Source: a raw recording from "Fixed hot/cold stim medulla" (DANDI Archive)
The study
Live larval zebrafish are imaged by two-photon microscopy while the water flowing past them is warmed and cooled, to ask how medulla neurons represent hot and cold.

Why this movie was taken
It is one of many optical planes recorded one after another, each during its own run of the same temperature sequence; it was not chosen for what it shows. Fish 94, 5 days old, nac -/-, Elavl3-H2B:GCaMP6s; plane index 11, aimed at the medulla (hindbrain), possibly with neighbouring regions. The calcium indicator is in neuronal nuclei: each small spot is a nucleus, brighter when its neuron is active. Single grey panel, 0-1068 s, 171 frames, each a 6.3 s average, so fast events are blurred; 0.893 µm per pixel. Approximate temperatures: 24.7 °C at start; cooling 31-81 s to 19.2; warming 81-107 s to 24.8; stepped warming 139-228 s to 33.1, with a dip to 28.7 at 198 s; slow drift to 31.4 by 324 s; cooling to 19.1 by 420 s; near 18.7 until 500 s; 24.5 by 544 s; 31.3 by 663 s, held to 740 s; 25.7 by 811 s; 19.1 by 925 s; 27.9 by 1011 s; 25.4 by 1053 s; 28.1 at end. Fixed contrast, light smoothing; no motion or bleaching correction; the focal plane can drift; speckle is photon noise; view may be rotated or mirrored.

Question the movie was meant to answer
Do nuclei in this plane change brightness with water temperature, and if so which, where and when?

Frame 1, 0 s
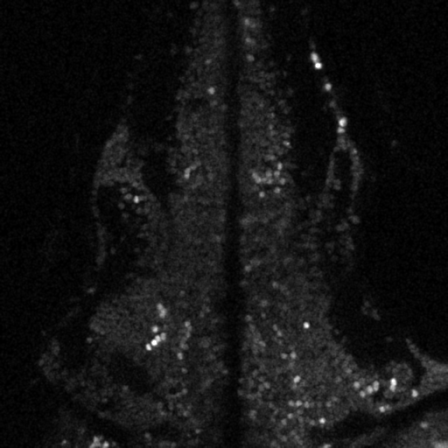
The hindbrain of this larva is at rest near 24.7 °C, with most neurons quiet and a sparse minority bright. Its two halves flank a nucleus-poor midline, narrowing at one end, probably toward the spinal cord, and widening at the other, probably toward the cerebellum and midbrain. Outside the brain, a string of bright nuclei and thin, looped cell sheets on the flanks probably belong to cranial ganglia and tissue around the ear.

In other larval zebrafish work, trigeminal and spinal sensory neurons detect water temperature and pass it to hindbrain circuits, which separate heating from cooling, and level from rate of change, to guide swimming. Spiking admits calcium that reaches the nucleus, where H2B-GCaMP6s brightens and then fades over seconds. The coming ramps test which neurons follow cold, heat or their changes.

The brightest nuclei already form local groups: an oblique row in one half of the wide region, scattered single cells opposite, and a paired cluster in the narrower region, stronger on one side. These may be tonically active neurons, cells responding to scan onset, or simply strong expressers. The left-right mismatch may reflect a tilted plane, so no cell can yet be called temperature-tuned.

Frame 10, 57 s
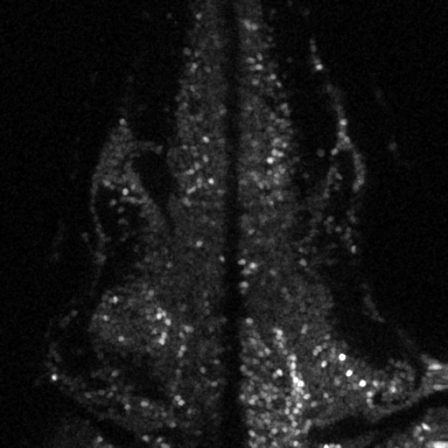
Cooling is now recruiting hindbrain neurons. From 38 s, just after the water starts to cool, H2B-GCaMP6s brightens in scattered nuclei of both halves of the narrow region, more strongly on one side, and the signal keeps building to 57 s, about halfway down the ramp. In the wide region, a few lateral neurons on that same side become very bright. The gradual build-up probably combines growing cold-driven input with the indicator's slow nuclear signal; falling temperature, cold itself, or swimming evoked by cooling could each drive it.

A column of neurons running parallel to the midline is less clear-cut: it was already brightening by 19-25 s, before cooling, and then intensified. The row in the opposite half dims slightly until about 50 s and only then recovers, so the response is not a general gain in brightness.

The 0 s clusters should not serve as a baseline: the anatomy changed by 13 s, indicating a focal shift, and held fairly steady afterwards. Rewarming will test whether these cells follow cold.

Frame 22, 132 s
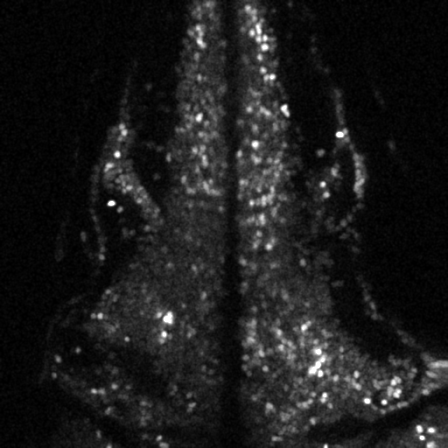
Rewarming switches the recruited neurons off, which supports a link to cooling. H2B-GCaMP6s peaks in both regions around 75 s, slips slightly by 82 s, the coldest point, then falls sharply by 94 s and is low by 107 s. The water is near 22 °C at both 57 and 94 s, yet these cells are bright while it cools and dim while it warms. Indicator lag would favour the opposite, so many probably follow falling temperature, or adapt, rather than report cold itself. The opposite row also brightens by 69-75 s, so its earlier slight dimming does not place it outside this response.

At 132 s, after a quiet spell, many neurons in both halves of the narrow region and others in the wide region brighten abruptly, before the next warming and near 24.8 °C. The narrow region slides about 2-3 µm along the body axis in the same frame. Once that slip is allowed for, roughly two-thirds of the bright nuclei match faint nuclei already in view at 126 s, so this is mostly a real population burst rather than newly sampled cells. A swim or struggle would explain both the burst and the slip, though neither tail nor muscle was recorded; a small depth change probably adds some cells.

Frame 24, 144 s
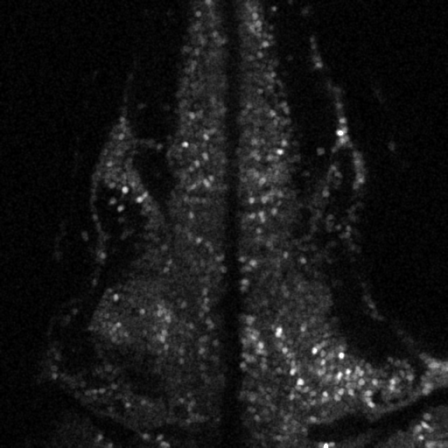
The hindbrain has just entered the warming ramp, which begins near 139 s, but no heat response can be read from this interval. Through 138 s the neurons recruited at 132 s stay bright, if anything slightly brighter. By 144 s, H2B-GCaMP6s is much dimmer across both halves of the narrow region, and the paired cluster in one half of the wide region has broken up.

The narrow region slides back by about 2 µm in the same frame, and about half of the nuclei that were bright at 138 s can still be found, dimmer. Together with the abrupt start, this suits a short burst of activity during a movement, which ends as the larva settles. The tissue around the ear also changes, with thin folds and a clear cavity appearing, so the larva has probably come to rest at a slightly different depth, and part of the dimming is loss of cells from the plane.

Neurons in the opposite half of the wide region remain numerous and bright, though partly in new positions, so heat recruitment cannot be separated from newly sampled cells. The rest of the ramp, if this plane holds, is the better test.

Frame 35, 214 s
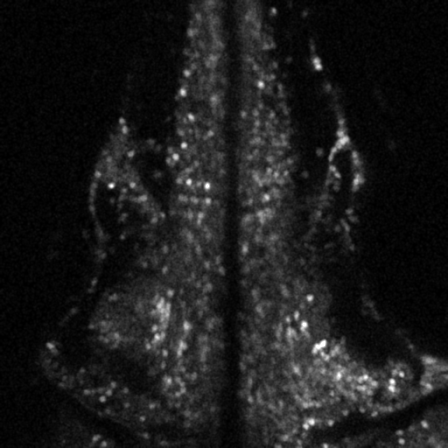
Warming now appears to recruit a small, one-sided set of hindbrain neurons. By 151 s, some 12 s into the ramp, two tight lateral spots, probably several nuclei, become very bright in the wide region, in the same half as the lateral cells recruited by cooling. Their H2B-GCaMP6s signal stays very high through 201 s, while more lateral neighbours reach their brightest at 176-188 s.

The main spot was dim at 113-119 s, at a steady 24.8 °C, in views with closely similar ear tissue, so firing explains it better than a passing focus shift. Heat itself, rising temperature or heat-evoked swimming could drive it. Several lateral neighbours dim by 201-207 s, just after the dip to 28.7 °C, and the main spot weakens at 207 s, then recovers in part by 214 s as warming resumes. That order fits warm-linked input, although adaptation could also contribute.

The view at 214 s is not a clean test: the ear tissue changes and many nuclei look streaked, so the larva has probably moved. The narrow region's brightening at 170 and 214 s coincides with similar tissue changes and cannot be assigned to heat.

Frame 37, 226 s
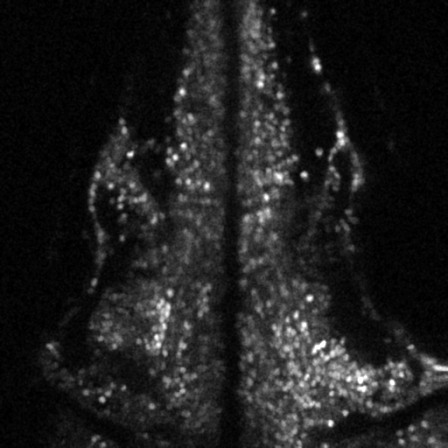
The hindbrain is nearing the heat peak, about 33 °C, and one half now looks more active than the other. From 214 to 226 s, H2B-GCaMP6s rises stepwise in many nuclei of that half, along the narrow region and across the lateral wide region. The opposite narrow half, which had already brightened at 214 s, holds about that level with its bright cells still distinct, while its compact row in the wide region strengthens by 226 s. Recruitment is therefore uneven rather than confined to one half.

Several landmark neurons in the more active half hold their positions, including a tight lateral cluster at the site of the main spot lit since 151 s, so heat-driven input or swimming could be recruiting their neighbours. However, nuclei also become crisper after the streaked 214 s view, two isolated cells outside the brain brighten on the same side, and the opposite ear tissue changes. A slight roll or settling of the fish could favour one half, so this asymmetry is not yet evidence of lateralised heat coding.

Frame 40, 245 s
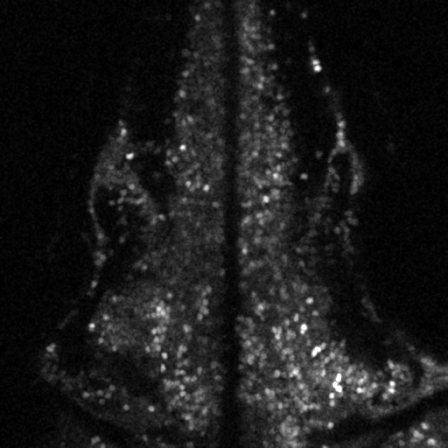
With the water just past its 33 °C peak and barely cooling, hindbrain activity appears to narrow from a broad population to a few strong groups. Between 226 and 245 s, H2B-GCaMP6s falls in many nuclei of the half that had just brightened, mostly by 232 s in its narrow region, while the opposite row loses its compact, bright form.

The lateral cluster, at the site lit since 151 s, stays bright throughout. Farther lateral, toward the wide end, a small group brightens from 232 s and is among the brightest by 245 s while its neighbours dim. That contrast argues against a general gain change. Persistence in hot water suits neurons reporting heat level or sustained swimming drive; the wider decline suits adaptation or sensitivity to warming rate.

Nuclei streak at 239 s, and flank cells dim too, so movement or refocusing probably contributes to the decline and could have brought the new group into view. Whether both groups fade during the slow drift to 31.4 °C will be informative.

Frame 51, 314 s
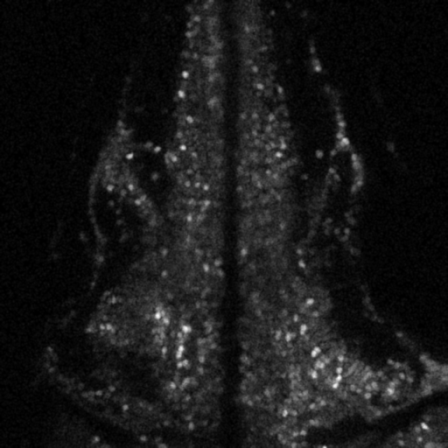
The heat-associated activity is waning cell group by cell group, while the water cools only slowly toward 31.4 °C. The wide-end group fades first: its H2B-GCaMP6s signal is strong through 264 s, weaker at 270-276 s and lost among its neighbours by 283 s. The lateral cluster, with one neighbour, stays very bright through 289 s, then drops by 302 s. Different timing under almost constant heat argues against both groups simply reporting temperature; adaptation, or intermittent swimming-related drive that ends at different times, is more likely.

The larva seems to shift between two postures, because two isolated cells outside the brain alternate in prominence. Views that look alike still show these declines (245 versus 283-289 s for the wide-end group; 276 versus 302 s for the cluster), so focus alone is a less likely cause.

At 314 s, a column in the opposite half brightens and the narrow region changes appearance on both sides. The ear tissue also looks different, so that recruitment may be newly sampled cells.

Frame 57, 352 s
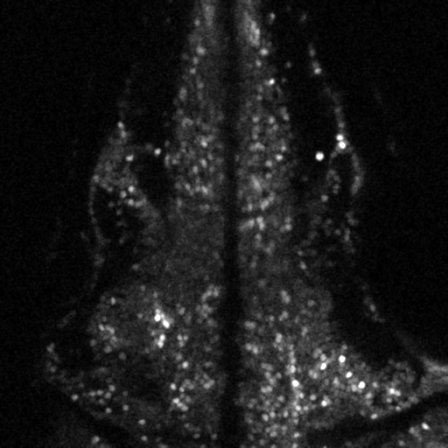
Renewed cooling is probably recruiting lateral hindbrain neurons a few at a time. The water begins to fall near 324 s and is about 28 °C by 352 s. In the half opposite the column noted at 314 s, H2B-GCaMP6s builds in single nuclei of the lateral wide region: one is prominent by 333 s, others join by 339-346 s, and several remain very bright at 352 s. A nucleus within a column nearer the midline also stays bright from 333 s. This staggered gain, while nearby landmarks mostly hold, suits neurons driven by falling temperature with differing thresholds, though cooling-evoked swimming or slow drift in depth could contribute.

That column itself appears abruptly at 320 s, before cooling, as the narrow region on the same side changes, so a focus shift probably explains it. The 314 s column fades by 333 s, consistent with newly sampled cells slipping away. Dimming at 346 s and recovery at 352 s in the narrow region accompany an isolated cell outside the brain, so its cold response remains uncertain.

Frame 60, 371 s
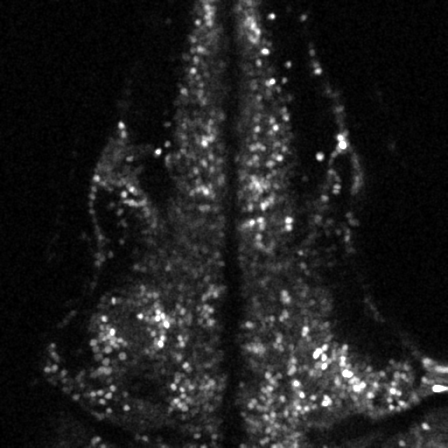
Cooling is now recruiting neurons in both halves of the hindbrain, so the response is broader than the one-sided start noted at 352 s. In that lateral group, H2B-GCaMP6s rises step by step: a few single nuclei at 352 s gain bright neighbours by 358 s and form a dense chain of very bright nuclei by 371 s. The opposite lateral wide region fills in more slowly, mainly by 364-371 s, and nuclei on both sides of the narrow region also strengthen.

The water is still about 25 °C, close to its starting temperature, so these cells probably follow falling temperature, or cooling relative to recent warmth, rather than absolute cold. Accumulating nuclear calcium signal and cooling-evoked swimming could add to the rise.

Many landmark nuclei brighten in place, including a pair where the narrow region begins to widen. However, the column near the midline loses definition and cells outside the brain change in both directions, so slow depth drift probably contributes.

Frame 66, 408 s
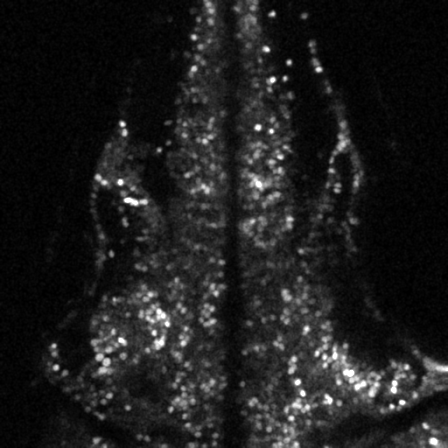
The two halves of the hindbrain now follow different time courses as cooling continues from about 25 to near 20.5 °C. In the dense lateral chain recruited first, H2B-GCaMP6s stays very high and broadens until about 383-390 s, then weakens modestly by 402-408 s, though many of its nuclei remain bright. The opposite lateral wide region, recruited later, has gained bright neighbours and holds its signal through 408 s.

A decline while the water is still getting colder does not suit neurons that simply report absolute cold. Adaptation to a steady fall, or waning swim-related drive, is more likely, with later-recruited cells perhaps having colder thresholds or slower input.

Slow depth drift remains a competing explanation: an isolated cell outside the brain fades early, a bright flank structure beside the chain is lost by 402 s, and the pair where the narrow region widens loses definition. The difference between halves could therefore partly reflect changing tilt.

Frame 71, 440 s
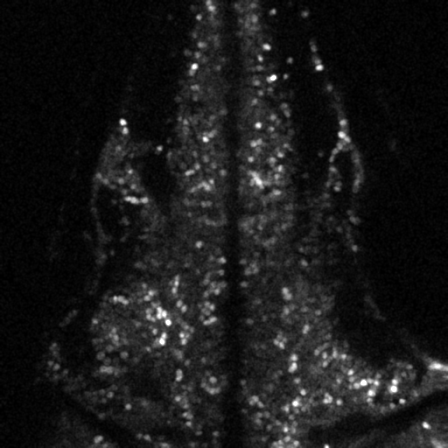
Much of the cooling-recruited activity is fading as the water stops cooling, although it is now as cold as it has been so far (about 19 °C from 420 s). H2B-GCaMP6s falls gradually from about 415-421 s in both lateral wide regions. One loses most of its outermost bright nuclei, while the lateral chain opposite thins to scattered bright cells. The narrow region dims more mildly. This strengthens the case that many of these neurons follow falling temperature or adapt, rather than report absolute cold; waning swim drive could look similar.

In one half, a compact cluster medial to the fading lateral cells stays bright through 440 s, as does much of the column beside the midline. These neurons could carry a sustained cold signal, or simply be tonically active.

Slow depth drift still contributes: ear tissue and cells outside the brain change, and a single nucleus emerging in the sparse zone between regions from 427 s may be newly sampled. The cold plateau to 500 s will test which cells persist.

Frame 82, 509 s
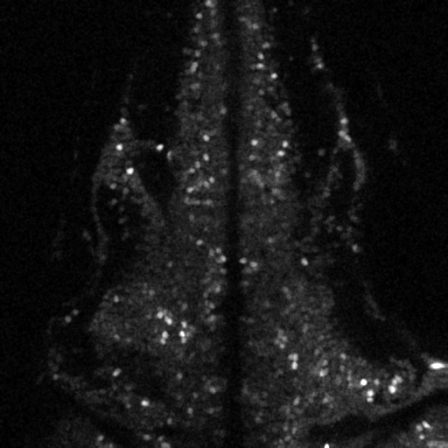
During the cold plateau near 18.7 °C, the hindbrain response thins to a smaller, persistent set of neurons. H2B-GCaMP6s fades gradually in the surrounding lateral cells, in much of the midline column and in a ring of nuclei farther toward the wide end, as expected if most cooling-recruited neurons adapt or follow falling temperature. Many nuclei in the narrow region instead hold a nearly steady signal through 490-496 s. The compact cluster loses its outer neighbours but keeps a core of strongly bright nuclei; a pair in the opposite half and a few cells of the lateral chain persist too. These, with the narrow-region set, are the best candidates so far for a sustained cold-level signal.

By 509 s, about 9 s into rewarming, the core dims and the opposite pair weakens, and the narrow-region set loses about a fifth of its brightness after a minute of stability. Single cells near the ear stay bright, so this is not a general loss of signal. Falling cold drive fits, but confirmation needs further warming, and some chain cells remain bright and may be tonically active.

Ear cells that emerged by 465 s show that slow depth drift probably adds to the gradual fading.

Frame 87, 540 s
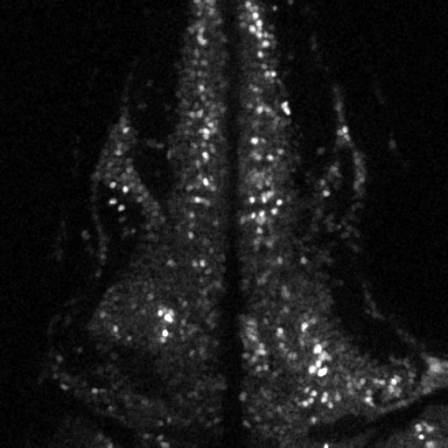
Rewarming is probably recruiting a new set of hindbrain neurons, although the water, at about 24 °C by 540 s, is not yet hot. In the half holding the lateral chain, a tight group just medial to it gains H2B-GCaMP6s stepwise from 521 s and is very bright by 540 s. In the narrow region, the opposite half strengthens first, from 521-528 s; this half follows mainly at 534-540 s. The stagger suits neurons driven by rising temperature, or by warming-evoked swimming, with different thresholds.

The compact cluster's core stays strongly bright through 540 s while its medial neighbours fade, so the dimming at 509 s was not loss of cold drive, and tonic activity now fits the core better than a cold-level signal. The pair opposite fades by 528-534 s, which remains compatible with cold drive.

Depth drift confounds much of this: one set of ear cells vanishes as another emerges, and the midline column dissolves. The abrupt new group beside the midline at 540 s may simply be newly sampled.

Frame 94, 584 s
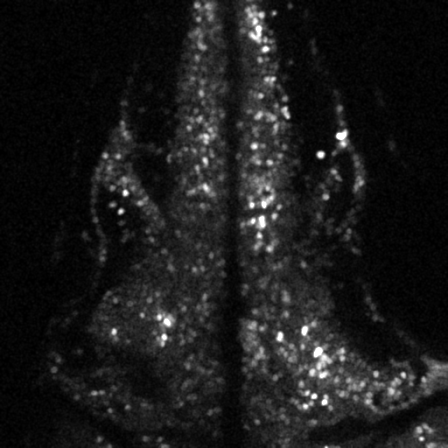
With rewarming over and the water almost steady, from 24.5 °C at 544 s to about 25 °C at 584 s, activity in the half holding the lateral chain appears to spread from the tight rewarming group to its neighbours. That group stays intensely bright through 553 s, then loses most of its bright nuclei by 565-572 s, leaving one dominant cell at 584 s. Over the same period, H2B-GCaMP6s rises in many more lateral nuclei, and two single cells nearer the midline strengthen. The early group's decline follows a roughly tenfold fall in warming rate near 544 s, so it fits rate sensitivity or adaptation. Its neighbours brighten with hardly any further warming, which suits slower input or swim-related drive better than warmer thresholds.

In the narrow region, a cluster in this half gains bright members by 547 s and largely holds them, while the opposite half dims from about 565 s. The compact core softens at 572 s but persists, still suiting tonic activity.

By 565 s the tissue has shifted slightly, and a cell near the ear emerges abruptly by 578 s, so altered depth or tilt could explain part of this redistribution.

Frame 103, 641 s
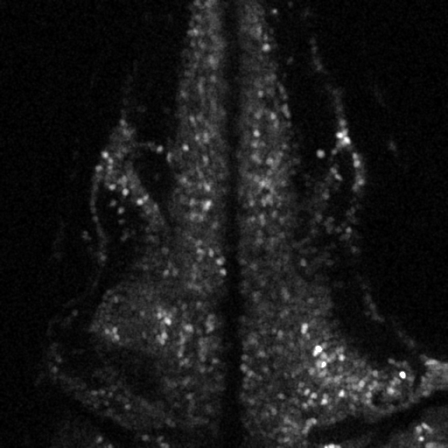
From 584 to 628 s the water stays near 25 °C, and there is little lasting new recruitment; the active groups mostly hold. The narrow-region cluster, bright since about 547 s, keeps the same nuclei lit without any changing temperature, suggesting swim-related drive, tonic firing or a slow after-effect of the rewarming. In the wide region, the dominant cell of the former rewarming group and several neighbours dim by 616-622 s, then recover at 628 s. The isolated cell near the ear on that side also fades and returns, so depth wobble explains this dip better than adaptation.

By 641 s, about 9 s into renewed warming and near 27 °C, the narrow-region cluster has disappeared, while new nuclei appear beside the midline in the opposite half and a far-lateral cell becomes very bright. Many nuclei look streaked and the ear folds change shape, so the larva has probably moved, and some of the swap is newly sampled tissue. The ear tissue at 641 s nevertheless resembles the view at 572-578 s, when the cluster was bright, so part of its loss is probably a real fall in activity at the onset of warming. The compact core, still visible but weaker, cannot be judged here.

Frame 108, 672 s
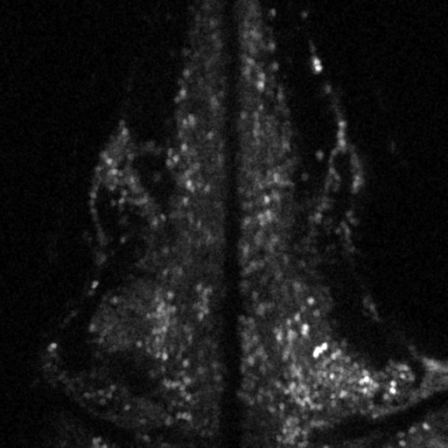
Warming from about 27 °C to the 31.3 °C reached at 663 s probably sustains and enlarges the active population in the half holding the lateral chain. A very bright neuron there, probably the dominant cell of the earlier rewarming group, gains an equally bright neighbour by 647 s. Both hold their H2B-GCaMP6s signal through 672 s, even as the tissue around them changes, so sustained firing explains them better than focus. Heat level, swimming drive or tonic activity could each supply it; the hold will help separate heat level from warming rate.

More neurons join around them: the lateral field brightens by 653-660 s, and a small group just medial appears at 660 s and persists. That appearance is less secure, because cells on the opposite flank emerge as well. The narrow region's activity swaps halves at 660 s, probably through tilt. The midline nuclei first seen at 641 s fade by 653-660 s, supporting their reading as newly sampled cells. The compact core grows diffuse and remains uninterpretable.

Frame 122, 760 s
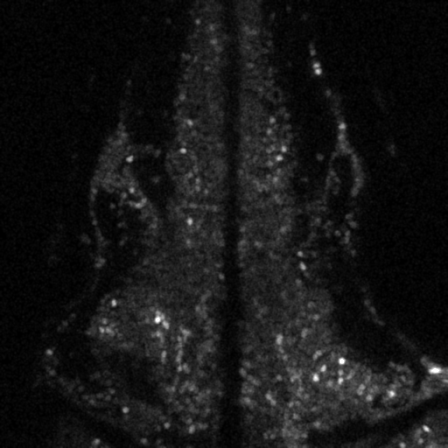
During the 31.3 °C hold, the very bright pair of neurons in the half holding the lateral chain is strongly active for much of the time. The pair shows similarly strong H2B-GCaMP6s at 672-685 and at 722-748 s, with a brief dip at 735 s, but is lost between. Ear tissue, flank cells and surrounding nuclei also differ between 672 and 704 s, so a change of depth may hide it. Yet the ear tissue at 704 s is nearly the same as at 722 s, when the pair is back, so a real pause in firing is also possible. With warming over, recurrence in hot water fits heat level, intermittent swim drive or tonic activity better than warming rate. The surrounding field is weaker at 729 s and partly refilled by 748 s, so its activity is less steady.

By 760 s, about 20 s into cooling and near 30 °C, this field and both narrow halves are much dimmer, and the pair is lost again. The ring-like arrangement of nuclei seen at 704 s returns. In that similar view, however, the neurons medial to the ring are far dimmer than at 704 s, suggesting that some heat-associated activity really is falling. Imperfect depth matching keeps this tentative, including for the newly bright cells opposite.

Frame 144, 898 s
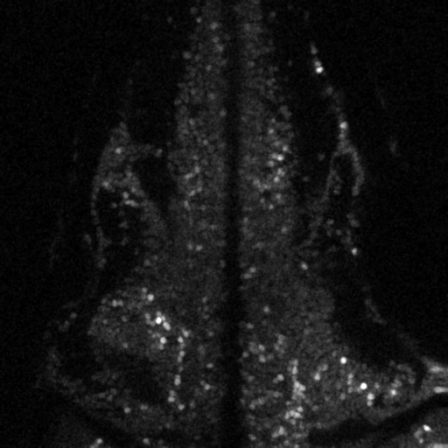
Lateral neurons in the half holding the lateral chain respond while the water is actively cooling and fall quiet when cooling nearly stops. During the first step, about 0.08 °C per second until 811 s, H2B-GCaMP6s jumps by 785 s, near 28 °C, in a scattered lateral set and in many nuclei toward the midline. Several of the lateral set stay very bright at 804 s while the medial cells already fade. Cooling then slows to about 0.02 °C per second; by 829 s, near 25 °C, most have dimmed, yet some remain faintly visible in place, so a fall in activity explains this better than lost focus. The water is no warmer than when they were bright, so these neurons probably adapt or follow cooling rate; waning swim drive remains possible.

When faster cooling resumes at 870 s, several of the same lateral sites brighten again from 880 s and keep gaining to 898 s, near 21.7 °C, a column nearer the midline strengthens, and the narrow region partly recovers. Return with renewed cooling supports rate sensitivity, though colder thresholds, swimming or small shifts in depth could add cells.

The opposite half's cluster, probably the compact core, stays bright throughout, further favouring tonic activity or strong expression over temperature coding.

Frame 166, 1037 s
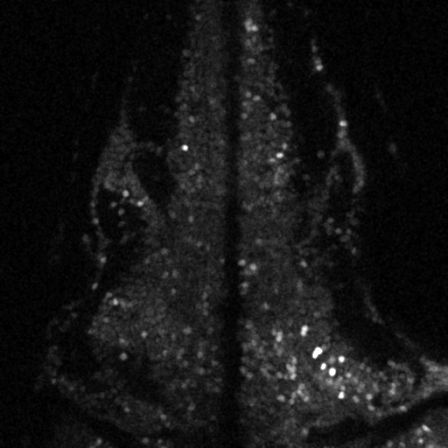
The end of the cooling recruits a broad hindbrain population, the cold plateau thins it, and rewarming then replaces it with a small, intensely active group. By 924 s, near 19.1 °C, H2B-GCaMP6s strengthens in both narrow halves and both wide regions. The water then stays near 18.5-19 °C until 973 s. The lateral cells opposite the compact core weaken by 942 s, while the water is still cold, which suits adaptation or sensitivity to falling temperature.

Many narrow-region nuclei and the compact core instead fade only modestly through 967 s, then drop sharply by 993 s, some 11 s into steep rewarming and near 22.6 °C. Sustained cold drive, removed by warming, fits the narrow-region set. My tonic reading of the core looks less secure, and cold-favouring activity is again plausible, but the core outlived the previous rewarming, and ear tissue changes quickly over the same seconds, so depth contributes.

From 993-999 s, near 23-24 °C, scattered lateral cells brighten in the half holding the lateral chain. By 1011 s, near 28 °C, a tight pair there becomes intensely bright, in much the same place as the earlier warm-lit pair. It stays bright at 1037 s, although the water is cooling again, which suits sustained warm or swim drive better than warming rate alone.

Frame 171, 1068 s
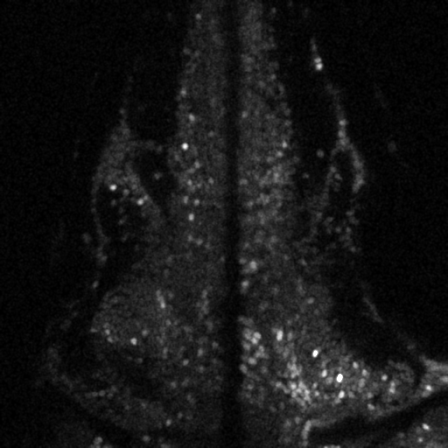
As the water cools from about 27 °C at 1037 s to 25.4 °C near 1053 s, the intensely active group in the half holding the lateral chain keeps firing. Its tight pair stays very bright through 1062 s, although membership changes around it. Most of the 2.5 °C cooling since 1011 s fails to silence these cells, which weakens heat level as their only drive; persistent swim-related or tonic activity fits better.

In the opposite half, a few lateral nuclei brighten at 1043-1049 s and fade by 1055-1062 s, around the turn to rewarming. Because nearby ear tissue looks much the same, brief cooling-driven firing is plausible.

At 1068 s, with water back near 28 °C, neurons from the midline to the lateral group brighten abruptly while the pair loses a member. Rapid rewarming could recruit them, but narrow-region cells swap and a new tissue edge appears, so a depth shift probably explains much of this. The recording ends before persistence can be tested.

